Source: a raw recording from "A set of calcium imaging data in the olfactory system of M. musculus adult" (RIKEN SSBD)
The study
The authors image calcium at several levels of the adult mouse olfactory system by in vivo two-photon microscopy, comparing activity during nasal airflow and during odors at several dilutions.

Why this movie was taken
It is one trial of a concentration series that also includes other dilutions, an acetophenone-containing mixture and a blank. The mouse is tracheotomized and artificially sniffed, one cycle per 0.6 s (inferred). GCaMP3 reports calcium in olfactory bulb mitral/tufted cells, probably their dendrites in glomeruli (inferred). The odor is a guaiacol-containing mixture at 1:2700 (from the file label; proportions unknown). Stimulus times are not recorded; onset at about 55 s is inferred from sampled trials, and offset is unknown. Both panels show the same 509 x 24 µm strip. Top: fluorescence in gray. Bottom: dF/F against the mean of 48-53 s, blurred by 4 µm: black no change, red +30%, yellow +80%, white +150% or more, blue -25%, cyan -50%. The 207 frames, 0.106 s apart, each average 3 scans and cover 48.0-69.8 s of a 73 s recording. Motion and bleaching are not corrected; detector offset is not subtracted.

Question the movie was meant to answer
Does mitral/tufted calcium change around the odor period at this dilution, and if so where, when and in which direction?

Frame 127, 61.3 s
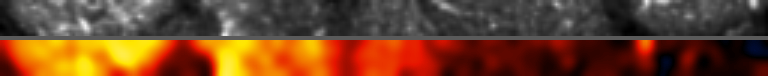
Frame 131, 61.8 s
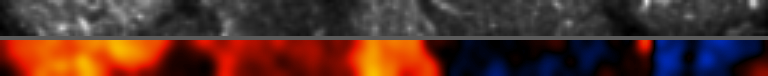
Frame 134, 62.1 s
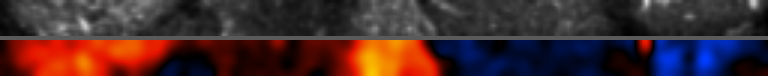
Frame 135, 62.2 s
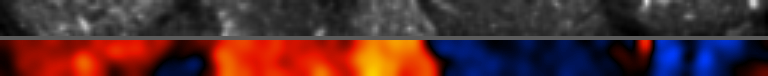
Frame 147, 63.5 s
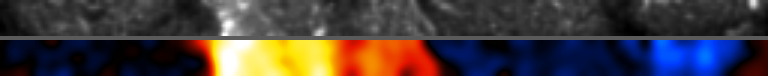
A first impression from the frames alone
The strongest glomerulus pauses after the probable odor offset, restarts in one step and stays sniff-locked for over 7 s. Frames: mitral/tufted calcium falls smoothly to about +6% at 62.1 s with no upstroke on the expected sniff. It then jumps across the whole territory by 62.2 s and peaks above +100% on each 0.6 s sniff, still about +100% at 69.6 s. Simple washout should decline steadily, not stop and restart at nearly the odor-period amplitude. The earlier notes report the same pause and restart within about 0.1 s at 1:8100, and a different course at 1:300. Inference: a brief inhibition or a flow interruption at switching may hide an input that never stopped. Alternatively, sensory neurons may leave a saturated or depolarization-blocked state, or airflow responses may be sensitised by the odor. The sniff locking favours continuing peripheral input.

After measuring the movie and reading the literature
Odor relay skips one sniff, then resumes
When the odor apparently switches off, one very sensitive relay station in a mouse's smell center misses one artificial sniff and then responds to every sniff again for at least 7.5 seconds, probably because some odor lingers; the skipped sniff may come simply from the switching of the air valve.

The cause could not be tested: there is no odor or flow record, no valve time, no image of the sensory terminals and no repeat of any dilution. What follows separates what is seen from what is inferred.

Air is drawn through this mouse's nose every 0.600 s, and mitral and tufted cells answer each sniff. Territory B misses no sniff before or during odor (0 of 19), misses exactly one after the inferred offset, and then misses none of 11. The same count holds at 1:8100. That is two events in two movies, in one glomerulus of one mouse. The fall is a single exponential with no hidden response. The restart covers the territory and lasts to the end of the movie. Frame averaging and smoothing could blur its edge, but could not delete a sniff; drift, repeated frames and saturation do not explain it.

The return is probably driven by residual odor. It is smaller at the weaker dilution, occurs in the strongest responder at weak dilutions, and peaks about 80 ms later in the sniff than during odor, part way to the airflow baseline. At 1:300 and with acetophenone 1:100, B fires for about 3 s, falls silent, and begins to recover only near 69 s, as a slowly clearing residue would predict. Sensitised airflow responses or odor-free persistence remain possible.

The skipped sniff is less interesting than it first seemed. Territory A bursts at both valve switches even in the blank. In the blank, the sniff at 62.0 s is also weak in all five territories: B rises 0.05, against a baseline mean of 0.22. Sniffing has not stopped, but the switch disturbs something without odor. Territories C and D at 1:300 resume at nearly the same sniff as B does at lower concentrations. A delivery or flow disturbance therefore leads, ahead of adaptation after a concentration drop and inhibition set off by the transient. None is excluded.

Several measurements oppose a general rule. E stays silent after offset at 1:2700 and 1:8100; C loses its sniff lock there; C at 1:300 was declining before offset; C and D show no clear return after acetophenone. The claim is confined to B at two dilutions.

The probable source, Iwata and colleagues 2017, is inferred and was not readable; its sixth figure or supplement may plot these traces. The nearest paper opened, PMC11908152, covers sensitive glomeruli that weaken at high concentration. Only the one-sniff gap and later-phase return would be new. An odor and flow record inside the nose, repeated over trials, would decide.

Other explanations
1. Adapted sensory neurons or bulb circuits fall silent after a drop in concentration, then recover (about 30%). For: two or three sniffs of build-up. Against: restart time barely depends on territory or dilution; the blank weakens too.
2. Inhibition triggered by the offset transient (about 20%). For: A bursts as B falls; fits settle below baseline (-0.21, -0.34). Against: the onset burst does not stop B rising; no inhibitory cell imaged.
3. Complete loss of nasal airflow (about 5%). Against: sliding-fit sniff amplitude in A is 0.12 and 0.14 in the gap against 0.11 and 0.12 before, though its burst inflates this, and A's direct upstroke is only 0.11 in both movies against 0.20 and 0.21. Partial loss is not excluded.
4. Leaving depolarization block: could explain silence at 1:300, not a fall to near zero and return at 1:2700.
5. For the return: odor-sensitised airflow response or odor-free 'afterimage' (about 20%). Not excluded.
6. Motion, splicing, saturation: not supported.

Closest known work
Nearest opened: PMC11908152 (passages read): sensitive mitral/tufted glomeruli respond less at high concentration. Same: B is strong at weak dilutions and suppressed at 1:300. Left as new: only the one-sniff gap and later-phase return after offset.
- PMC3578271 (passages): OFF responses in 3% of responding juxtaglomerular cells, 2% of glomerular regions; transient, not a pause and return.
- PMC3610170 (passages): apparent offset responses from sniff bursts; here sniffing is artificial.
- PMC7378796 (passages): sniff locking and odor phase advance; no offset pause found.
- PMC8369031: adaptation review, one passage and a reference list. PMC8474650, PMC5719977: opened, search words not matched. PMC9352350, PMC5890244: no matching result in passages.
- Patterson, Lagier and Carleton 2013 (PMC3761593): not available. Its title reports a post-odor 'afterimage', so persistence itself is probably known; the gap could not be checked.

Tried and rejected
Motion, repeated frames, saturation. A hidden upstroke in the gap. A phase estimate at 0.62 s, replaced by 0.600 s. 'Only B restarts': C and D resume at 1:300. 'The sniff is unaffected': the blank shows a weaker sniff at the same moment, so adaptation is no longer my first choice. 'A restart is general after offset': rejected, since at 1:2700 and 1:8100 E stays silent and C loses its sniff lock, and at acetophenone 1:100 C and D show no clear return. Ten searches found no one-sniff post-odor pause.

